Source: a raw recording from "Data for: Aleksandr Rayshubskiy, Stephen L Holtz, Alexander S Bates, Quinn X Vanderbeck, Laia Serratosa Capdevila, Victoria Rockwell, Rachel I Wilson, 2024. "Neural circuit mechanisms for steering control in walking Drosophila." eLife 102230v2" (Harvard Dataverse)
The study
The authors study how neural circuits control steering in walking Drosophila. This deposit holds 177 two-photon trials of the central complex, from four experimental and four control flies. Labels suggest that pump puffs (presumably ATP) were meant to activate P-EN1 neurons through the ATP-gated channel P2X2 while E-PG compass neurons were imaged; controls lack the P-EN1 driver. All of this is inferred.

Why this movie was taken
It is one trial of that collection, experimental fly 19, trial 4, not chosen for what it shows. The living fly is inferred to be tethered on a ball; walking is not shown. Top: green is inferred GCaMP6f in E-PG neurons (brighter when calcium rises), magenta the red detector (source unknown). Bottom: green dF/F of the same field, black-red-yellow-white for 0 to 3.0, relative to each pixel's 20th percentile. 250 frames, 0.242 s each, 0 to 60.5 s. Inferred puffs at 4.0, 19.5, 28.6, 38.6 and 55.3 s; substance, dose and site are not recorded. Each frame averages 3 volumes of 16 planes, so depths overlap. Smoothed, no motion correction: brain movement can also change dF/F. The neuropil is not named (possibly the ellipsoid body) and may extend out of the field; scale and orientation unknown.

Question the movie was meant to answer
Does the level or position of the green calcium signal change over the trial, and is any change related in time to the puffs?

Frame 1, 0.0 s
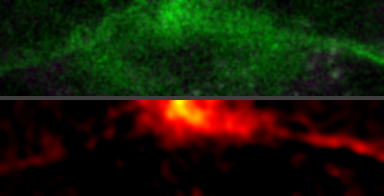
E-PG neurons are the fly's compass cells. In other work, each one has its dendrites in one wedge of the ring-shaped ellipsoid body and sends its axon to the protocerebral bridge and gall. Local excitation and broad inhibition let only neighbouring wedges be active together, forming one "bump" of activity that tracks heading. P-EN1 neurons carry turning signals from the bridge back to the ring, offset by about a wedge, and so push the bump around as the fly turns. The experiment apparently drives P-EN1 cells artificially: ATP puffs should open P2X2 channels in them, and GCaMP6f calcium shows whether the E-PG bump jumps to a new position.

Before the first inferred puff at 4.0 s, the E-PG population already holds one dominant zone of activity. Calcium peaks near the apex of the arched neuropil, about twofold above each pixel's low reference, and tapers along one shoulder, while the other flank and the dimmer interior stay near baseline. This fits a compass bump, if the arch is part of the ellipsoid body, though the active zone is cut off by the field's edge. A thin process leaving the same shoulder is also raised, perhaps an E-PG neurite bundle, or slight brain movement across a sharp edge.

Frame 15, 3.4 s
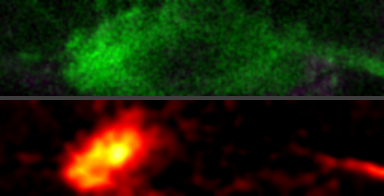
The E-PG compass signal travels around the neuropil before any puff, so the circuit is moving its own bump. Activity first slides from the apex down the shoulder and weakens until about 1.7 s, then strengthens again at the apex by 2.2 s. It sweeps down the opposite flank by 2.9 s and settles there by 3.4 s, compact and more than twofold above reference, while the apex and first shoulder fall back toward baseline.

Neighbouring wedges light up in turn and old ones go quiet, as expected if local excitation recruits the next E-PG cells while broad inhibition silences the rest. The neuropil shifts by only a few percent of its height, so brain movement cannot explain this. The fly is probably turning, with its own P-EN input pushing the bump, though walking is not shown. The weak phase may be a real drop in E-PG drive, or activity partly outside the field.

The side process follows the bump: it is brightest when the apex is active at 2.2–2.4 s and nearly halves by 3.4 s, when the bump sits on the far flank. It is probably an E-PG neurite bundle serving wedges near the apex. Later jumps must be judged against this spontaneous movement.

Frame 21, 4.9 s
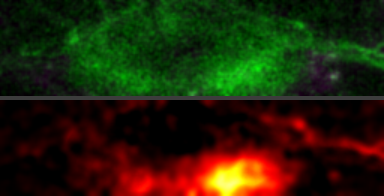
The E-PG bump relocates within about half a second of the first inferred puff (4.0 s), and it looks more like a jump than the earlier sweep. The old flank holds steady through 4.1 s. At 4.4 s it has dimmed while a second zone appears across the neuropil; by 4.6 s the new zone dominates, and by 4.9 s it is broader and above twofold. The apex stays near baseline, so activity did not travel back over it.

If the puff excited P-EN1 cells, they probably drove E-PG cells in new wedges, whose recruitment of broad inhibition silenced the old bump. The dim coexistence fits that competition, but averaging volumes could blend a rapid sweep along the lower arc, partly out of view. A spontaneous turn also remains possible from one puff.

Slight tissue movement sharpens some edges but cannot exchange these broad zones. The side process stays fairly dim throughout, as expected while the apex is quiet.

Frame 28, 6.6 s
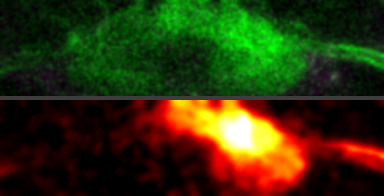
The E-PG bump first strengthens nearly in place, then travels through neighbouring wedges and keeps a single identity. From 4.9 to 5.8 s it stays on the lower arc while its peak dF/F climbs to about 3. It then climbs the adjoining flank by 6.1 s, reaches the shoulder by 6.3 s and spreads into the apex by 6.6 s, as the lower arc dims. The rest of the ring stays near baseline, so broad inhibition probably still confines the activity.

This direction continues the pre-puff sweep from the apex down the opposite flank. My earlier preference for a jump is therefore weaker: the bump may have crossed the partly hidden lower arc, completing about one lap since 2.2 s. Continued turning could explain this, and lingering P-EN1 drive after the puff could add to it.

The stronger calcium could reflect greater P-EN drive or faster turning, which raises bump amplitude in other work, but some of the gain may be activity moving fully into view.

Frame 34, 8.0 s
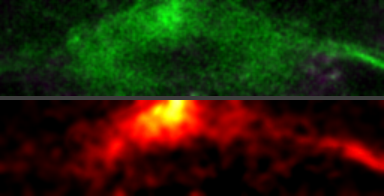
The E-PG bump loses strength and sharpness, then re-forms around the apex. From 6.6 to 7.0 s calcium on the shoulder falls from about threefold to twofold above reference while the apex stays active. By 7.3–7.5 s no wedge clearly dominates: a weak remnant persists on the shoulder, while the opposite flank rises from near baseline to about onefold. The apex regains activity at 7.8 s and is compact and about twofold by 8.0 s, as both flanks fade.

Weaker E-PG firing probably recruits less broad inhibition, letting distant wedges become mildly active until local excitation again favours one group. Slow GCaMP decay may account for the shoulder remnant. Reduced turning or walking could lower the drive. The side process dims and recovers in step with the apex while the tissue hardly moves sideways, as a bundle carrying E-PG activity would, although movement in depth is not excluded.

A similar weak phase preceded the first puff, so this one, more than 3 s after it, need not be puff-evoked.

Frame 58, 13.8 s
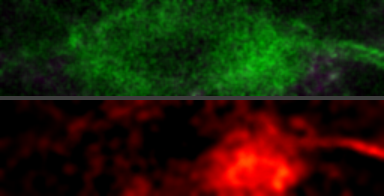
The E-PG bump hovers around one sector for about five seconds, then moves to the far side of the neuropil with no puff nearby. From the apex it extends down the flank away from the side process by 9.0 s, and it is centred between the two at 10.0 s, with dF/F near 2. It broadens by 10.9 s, weakens to about 1 at 11.9 s and partly recovers by 12.9 s. At 13.8 s that sector is near baseline, and E-PG cells on the process-side flank dominate, with dF/F around 1.4.

The hovering probably reflects small heading changes, held together by local excitation. Between 12.9 and 13.6 s the far-flank group fades in place while a new group grows from a faint rise on the process-side lower arc, with little activity visible between them. That looks like two competing groups, unless a weak bump slipped through the part of the arc outside the field.

Ending more than nine seconds after the first puff, this relocation shows that such an exchange needs no P-EN1 stimulation. It is slower and weaker than the one at 4.4–4.9 s, however, so it counts only partly against a puff effect.

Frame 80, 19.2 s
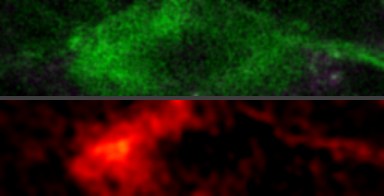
The E-PG bump reverses direction and crosses the neuropil with no puff in this interval. E-PG activity climbs from the process-side flank to its shoulder by 14.8 s, reaching about twofold above reference, and is weak across the shoulder and apex at 15.6 s. It returns, strong again, to the same flank by 16.5 s, climbs once more to the shoulder by 17.0 s, then abruptly weakens and is low on the arc by 17.5 s. The far flank, already faintly active then, matches it at 18.2 s, leads by 18.5 s and holds most of the activity at 19.2 s, with an arm reaching the apex.

The fly probably turned one way and then back, with its own P-EN input pushing the bump. The two zones at 17.5–18.2 s could be competing groups, or one bump spread across the partly hidden lower arc. A two-zone handover therefore also occurs without a puff just beforehand, but it runs opposite to the one at 4.4 s and takes about a second rather than half of one.

At the 19.5 s puff the bump may already be moving toward the apex, so continued travel that way would not be evidence of P-EN1 drive.

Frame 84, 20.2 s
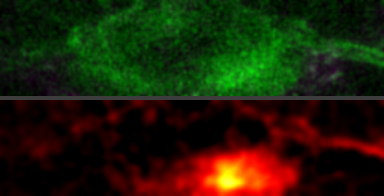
The E-PG compass bump collapses and re-forms across the neuropil within about 0.7 s of the second inferred puff (19.5 s). Just before it, the far-flank group strengthens and extends toward the apex, and at 19.7 s it still holds that sector, slightly weaker. By 19.9 s the old wedges have dropped well below onefold while the lower arc rises faintly. By 20.2 s E-PG cells on the process-side part of that arc dominate at about 2.4, and the old sector is near baseline.

The bump did not continue its travel over the apex, since the process-side shoulder stays low, so momentum alone does not explain this. P-EN1 drive probably excited the new wedges, whose broad inhibition silenced the old ones. A fast backward sweep through the lower arc or a spontaneous turn remains possible.

The handover resembles that at 4.4–4.9 s, also far flank to lower arc, which restores some weight to a puff effect, though two events cannot settle it.

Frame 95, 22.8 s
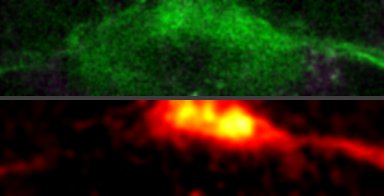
The E-PG bump strengthens on the lower arc, nearly loses its place to a rival group, then climbs through neighbouring wedges to the apex. Calcium peaks near threefold above reference at 20.7 s. By 21.1 s it is falling while E-PG cells on the far lower flank rise, and at 21.4 s the two zones are almost equal, each little above onefold. By 21.9 s the far group is near baseline and the process-side flank dominates. The bump weakens across flank and shoulder at 22.4 s and is strong from shoulder to apex at 22.8 s.

The weakened first group probably released the far wedges from broad inhibition before local excitation restored the original side; a brief swing back through the partly hidden arc would look similar.

The later path repeats the one after the first puff: lower arc, process-side flank, shoulder, apex, about 3 s after the puff. That repetition favours lingering P-EN1 drive, but E-PG activity also climbed this flank unprompted at 13.8–14.8 s.

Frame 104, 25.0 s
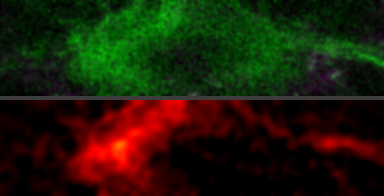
The E-PG bump carries its momentum over the apex, reaches its greatest strength there, then stalls and loses drive. By 23.3 s calcium has left the process-side shoulder and fills the apex and upper far flank at or above the threefold display ceiling. It stays there through 23.8 s while weakening, draws back toward the apex at 24.3 s, and at 24.8 s is a diffuse band of about onefold across both shoulders. By 25.0 s E-PG cells on the far flank lead again, modestly.

The fast sweep and high peak fit strong P-EN input, whether from a turn or lingering puff effect. The fade probably reflects falling drive, with local excitation re-forming a bump afterward; GCaMP decay would smooth the decline. The first puff was also followed by a climb, a collapse near the apex and recovery, though later peaks and timings differ.

The side process brightens and fades with the bump here, supporting a neurite bundle carrying E-PG activity, although movement in depth could dim both.

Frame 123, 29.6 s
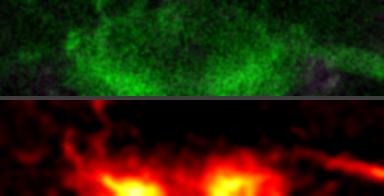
The E-PG bump sits on the far flank before the third inferred puff (28.6 s), then slides onto the lower arc within a second of it. Activity is compact on the flank at 25.8 s, weakens and slips to the far lower arc by 26.5 s, and is back by 27.2 s. At 28.9 s it is still in place, but near threefold. By 29.2–29.4 s it has moved down onto the far lower arc at the display ceiling, and by 29.6 s the flank has largely faded while both sides of the arc reach about 2.5.

P-EN1 drive probably first strengthened the bump, then pushed it through neighbouring wedges, so all three puffs so far precede a far-flank-to-lower-arc change. Unlike the weak split at 21.4 s, the two zones are joined by activity of about 1.4 or more where the arc meets the field's edge, so one broad bump in transit fits better than two competing groups. The 26.5 s excursion shows that slipping onto the arc needs no puff.

The side process looks brighter in dF/F at 27.2 s with the bump in the same sector, but brain jerks of about 5% of the neuropil's height begin at 26.7 s and its raw calcium signal stays low, so this does not count against it carrying E-PG activity.

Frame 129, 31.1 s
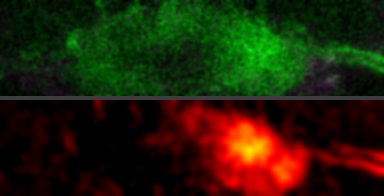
The E-PG bump completes its crossing of the lower arc and climbs the process-side flank. At 29.9 s the process-side zone is slightly stronger, with activity still continuous along the visible arc, but both sides then weaken together through 30.4 s. By 30.6 s the far zone has largely faded and a broad, modest group (dF/F just above 1) fills the process-side flank. It strengthens to about 2 by 30.9 s, then its peak reaches the shoulder, with a faint arm toward the apex, by 31.1 s.

This is probably one wide bump shifting up from the partly hidden arc, with local excitation recruiting the wedges ahead and broad inhibition silencing those behind. The joint decline midway suggests falling shared drive, perhaps as the puff's effect waned; two groups competing until one won also remains possible.

All three puffs have now been followed by a climb up this flank, reaching the shoulder about 2.3–3 s later. This strengthens the case for a puff effect, although similar unprompted climbs and possible turning keep it open. Slight depth movement sharpens the ring and splits the side process into two strands, but cannot explain the bump's ordered climb.

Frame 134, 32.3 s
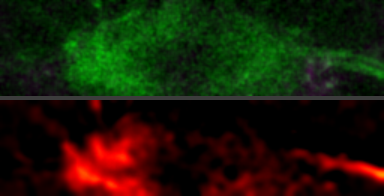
The E-PG bump loses its drive before completing the climb, and the population re-forms it on the far flank. Calcium on the process-side flank and shoulder drops from nearly twofold to about onefold above reference within a quarter second. By 31.6 s both flanks are similarly weak, and the far side leads only slightly at 31.8–32.1 s. At 32.3 s E-PG cells there reach about 1.4, while the old flank is near baseline.

The drop is about as fast as GCaMP6f can decay, so E-PG firing probably fell abruptly. Weaker broad inhibition would then let distant wedges share activity until local excitation favoured one group. The apex stays faint throughout, so a strong bump did not cross it, though a weak one could have.

Unlike the first two post-puff climbs, this one ends at the shoulder, so any puff effect does not set a fixed path. The side process brightens and shifts from 32.1 s as tissue edges sharpen, so movement probably contributes there, but it cannot easily explain the broad exchange between flanks.

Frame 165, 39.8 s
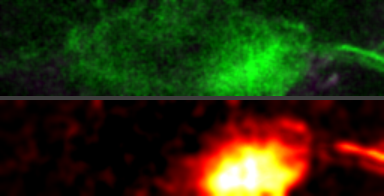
The E-PG bump wanders within one sector, then crosses to the process-side lower arc within about half a second of the fourth inferred puff (38.6 s). From 33.5 to 34.7 s it is weak (dF/F near or below 1), spread from the far flank toward the apex. It is compact on the far flank at 36.0 s and near the apex at 36.4–37.7 s. It then slides back down the far flank and rests there, at about twofold, by 38.4–38.6 s. At 38.9 s a small process-side zone appears; by 39.1 s it dominates, and by 39.8 s the far flank is near baseline while the new E-PG group is at the threefold ceiling.

P-EN1 drive probably recruited these wedges, and broad inhibition silenced the old ones. Four of four puffs have now preceded an exchange from far flank to lower arc, strengthening the case for a puff effect. This time, though, the bump had been moving in the same rotational direction during the second before the puff, so a turn already under way may have contributed. Because the starting sector was similar each time, the puff could set a position or add a shift.

The side process is dim with the bump on the far flank at 36.0 s and bright when it nears the apex at 36.4 s, as a bundle from wedges near the apex would be. The brain also jerks around the puff, but this cannot swap activity between flanks.

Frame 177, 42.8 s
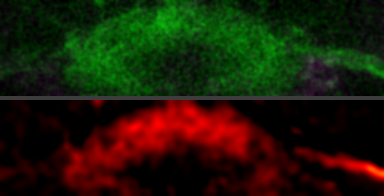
The E-PG bump climbs the process-side flank at full strength, then stalls and loses drive before crossing the apex. By 40.3 s calcium at the threefold ceiling fills that flank and shoulder while the lower arc fades. The peak then stays on the shoulder, with a tail toward the apex, falling to about twofold by 40.8 s and onefold by 41.8 s. At 42.3 s no wedge dominates, and by 42.8 s a broad band, mostly below onefold, spans the apex, both shoulders and the far flank.

This decline takes about two seconds, longer than GCaMP6f decay alone should, so E-PG firing probably tapered as puff-evoked or turning-related P-EN drive waned. Weaker E-PG firing then recruits less broad inhibition, leaving distant wedges mildly active together.

All four puffs have now preceded a climb up this flank and then a collapse, supporting a transient puff effect. The climb comes sooner this time, about 1.7 s after the puff, and weak phases also occur without puffs.

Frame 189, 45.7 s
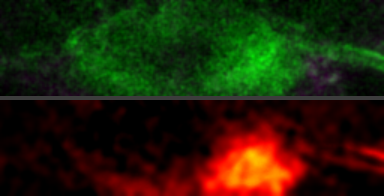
The E-PG population re-forms its bump on the far flank, loses it, then becomes strongly active on the process-side lower arc and flank, seven seconds after the last puff. The broad band retreats from the process-side shoulder by 43.2 s and gathers into a compact far-flank group of about onefold by 44.2 s. That group weakens well below onefold by 45.2 s. At 45.4 s both sides are weakly and equally active, and by 45.7 s the opposite group reaches about twofold while the far flank falls near baseline.

Local excitation probably rebuilt a bump under low drive, and a new turn then supplied strong P-EN input. The faint trail along the far lower arc at 45.7 s suggests a rapid sweep that way, with GCaMP decaying behind it; the apex stays quiet. A jump remains possible.

This exchange resembles the post-puff ones in route and speed, so a crossing does not need a puff and my four-of-four argument is somewhat weaker. It is less strong than most of them, however, and the old bump had already faded here, whereas before the puffs it was clearly active. Away from the puffs, an active far-flank bump has usually stayed there or drifted toward the apex.

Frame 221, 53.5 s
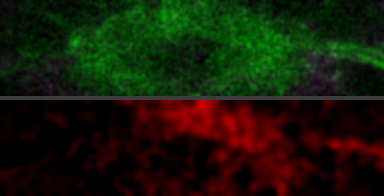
The E-PG bump swings back and forth over the process-side half of the neuropil and the lower arc, with no puff for at least seven seconds. From the process-side flank it slips down to two lower-arc zones of about 1.5 to 2 at 46.9 s, then returns to the flank by 47.4–47.9 s and reaches the shoulder, with an arm toward the apex, at 49.6 s. By 50.8 s it is back low on the arc at about onefold, and by 51.5 s it leans onto the far lower arc. It occupies the process-side flank again at 52.2 s and fades to a weak band from shoulder to apex at 53.5 s.

The fly probably turned both ways, its own P-EN input moving the bump before drive fell. The paired zones are probably one bump centred on the partly hidden arc, because activity dips but does not vanish between them, though competing groups remain possible. A large brain jerk just before, at 46.7 s, may distort their shape.

The split, climb and fading that followed puffs thus recur unprompted, though weaker than after the puffs, so that later sequence is poor evidence for P-EN1 stimulation. If the bump stays near the apex, the 55.3 s puff will test a new starting sector.

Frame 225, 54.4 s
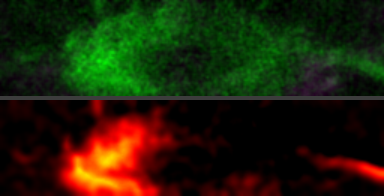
The E-PG population rebuilds a strong bump on the far flank with no puff since 38.6 s. The weak band shifts over the apex toward the far shoulder by 53.7 s, while a second rise begins on the far lower arc. The lower rise grows faster at 53.9–54.2 s, and by 54.4 s E-PG calcium fills the far flank compactly at about twofold above reference, as the apex and process-side flank fall to baseline.

The new group leads at its lower end first, so it was probably rebuilt on the far lower arc and flank by local excitation, or entered through the partly hidden arc, rather than being the weak apex band carried over. Renewed P-EN or turning-related drive probably restored E-PG firing, and broad inhibition cleared the other wedges. The largest brain jerk of the trial, about 6% of the neuropil's height, falls at 53.7–54.4 s and sharpens the lower edge and side process, but the flank's rise remains after allowing for that shift.

The 55.3 s puff may therefore not test a new starting sector, as I had hoped: 0.9 s before it, the bump is back where the other four puffs found it.

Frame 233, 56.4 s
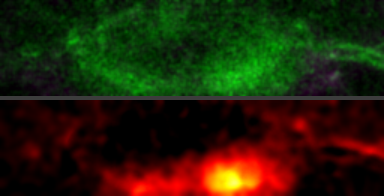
The E-PG bump reverses course around the fifth inferred puff (55.3 s) and sweeps through the lower arc to the process side. Before the puff it climbs from the far flank toward the apex, reaching about 2.5 in dF/F at 55.2 s. By 55.4 s activity has weakened and spread back down that flank, where it centres at about onefold by 55.6 s. E-PG cells on the far lower arc lead at 55.9–56.1 s, with a weaker process-side zone, and by 56.4 s the process-side group dominates at about 2.5.

This ordered passage favours travel over a jump, with the two zones as a brief handover. P-EN1 drive probably pushed the bump against its prior direction, and all five puffs now precede arrival on the lower arc. However, the retreat is already visible in the quarter-second sample that contains the puff, perhaps too soon for ATP to act, so a spontaneous turn may contribute.

The starting sector was higher than I predicted, so a similar endpoint hints at a preferred position rather than a fixed shift. Slight sharpening of the ring late on cannot produce this sequence.

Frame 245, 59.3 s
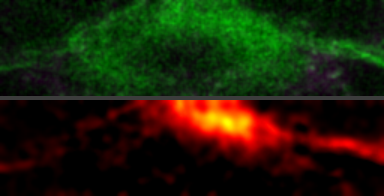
The E-PG bump strengthens on the process-side lower arc, almost loses its drive, then recovers and climbs to the apex. Calcium nears threefold above reference at 56.9 s, falls to below onefold by 57.8 s, and a faint group appears on the far lower arc. That rival is gone by 58.3 s, as the process-side flank regains activity. The bump then reaches the shoulder at 58.8 s and spans shoulder to apex, above twofold, by 59.3 s.

The fall probably reflects waning puff-evoked or turning drive, which briefly relaxed broad inhibition. The regrowth suggests fresh P-EN input, perhaps from a turn, because a decaying puff effect alone should not strengthen again.

Similar dips followed the second and third puffs, and all five puffs have now preceded this climb. However, it reaches the shoulder about 3.5 s after this puff, versus 1.7 s after the fourth, so the arrival on the lower arc is the better candidate for a puff response. Depth movement may sharpen the processes on both sides at the end.

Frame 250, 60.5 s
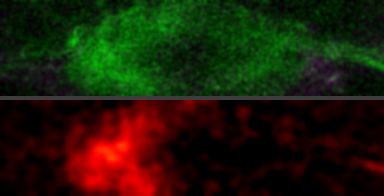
The E-PG bump carries on over the apex, peaks there, and comes down the far flank by the end of the trial. Calcium concentrates at the apex by 59.5 s and reaches the threefold display ceiling at 59.8 s as the process-side shoulder fades. By 60.0 s the apex has fallen to about 1.4 while weak activity spreads down the far flank. E-PG cells there lead by 60.3 s, and at 60.5 s they form a broad group of similar strength reaching the lower arc.

The fly's own P-EN input during continued turning probably moved the bump through successive wedges, and its drive fell after the apex. The bump thus returns to the flank where the puffs found it, about 5 s after the last one, as it did 4–6 s after each earlier puff. In four of the five cases it got there by completing a lap over the apex rather than by backing up. A fly turning back to a preferred heading would produce such a return, but so would continued turning.

Across the trial, all five puffs preceded a far-flank-to-lower-arc exchange, while an active far-flank bump rarely made that crossing unprompted, which favours a P-EN1 effect. The few unprompted exchanges mean that walking data, control flies and more trials are needed to establish it.

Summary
E-PG compass neurons hold one bump of activity: in other work, P-EN cells shift it as the fly turns, its strength rises with turning speed, and blocking P-EN output weakens it (PMC5440168). Here, if the neuropil is the ellipsoid body, the bump mostly kept one identity while its position and strength changed.

It swept from the apex to the far flank by 3.4 s, before any puff. After each inferred puff (4.0, 19.5, 28.6, 38.6, 55.3 s), activity left the far flank, or the nearby apex side at 55.2 s, and came to dominate the process-side lower arc within about 0.5–1.3 s. The crossing looked like a jump at 4.4 and 19.9 s but was an ordered slide at 28.9–29.9 and 55.4–56.4 s. The bump then climbed the process-side flank, reaching the shoulder about 1.7–3.5 s after each puff, and was back on the far flank 4–6 s after it, usually by completing a lap. It also crossed without a nearby puff at 12.9–13.8 and 45.2–45.7 s, and the opposite way at 17.5–18.5 s. Between strong phases, activity became weak or diffuse (7.3–7.5, 24.8, 42.3 s) before a bump re-formed. The side process brightened when the apex was active, so it is probably an E-PG neurite bundle.

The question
Largely answered for this trial. Calcium level and position clearly change: the active sector circles the neuropil several times, while dF/F ranges from below 1 to the threefold ceiling. Brain jerks, frequent after 26 s, cannot explain these broad exchanges, which remain after allowing for them.

The position change is related in time to the puffs. All five preceded arrival on the process-side lower arc, whereas away from puffs only 4 of 50 samples with the bump on the far side led there within 1.2 s. In another trial of this fly (21), all four puffs were followed by arrival on the same arc, within about half a second. In another P-EN1 fly (23, trial 14), four of four puffs ended at one lower-arc site. In two control flies (18 puffs) there was no shared displacement: strong bumps mostly stayed in place, although many control bumps were weak. This supports a P-EN1 effect. Limits remain: at 38.6 s the bump had just been moving that way, the 55.3 s retreat began in the same sample as the puff, and walking is not shown.

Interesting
1. Puffs were followed by similar endpoints, even when the fifth started nearer the apex, and fly 23's bumps came from the other side. P-EN1 stimulation may favour certain wedges, perhaps through local ATP spread, rather than add a fixed shift. Moderate confidence. In both trials of this fly checked, all nine puffs found the bump on the far side, which it occupied only about 40% of the time, so puffs may have been timed to heading or behaviour. Test: puff at random bump positions and move the pipette.

2. After each puff the bump returned to the far flank within 4–6 s. The fly may have felt itself off course and turned back; in other work, flies make compensatory turns after their visual environment is jumped (PMC10881397). Low confidence, since it also circled unprompted. Test: compare walking rotation with bump rotation after puffs.

3. Two lower-arc zones were strong together at 29.6 s, and weaker at 46.9 s. Activity continued between them, and at 29.6 s followed a slide, so one wide bump crossing the partly hidden arc is likelier than two bumps. Moderate confidence. Test: image the whole ring, or E-PG activity in the protocerebral bridge.

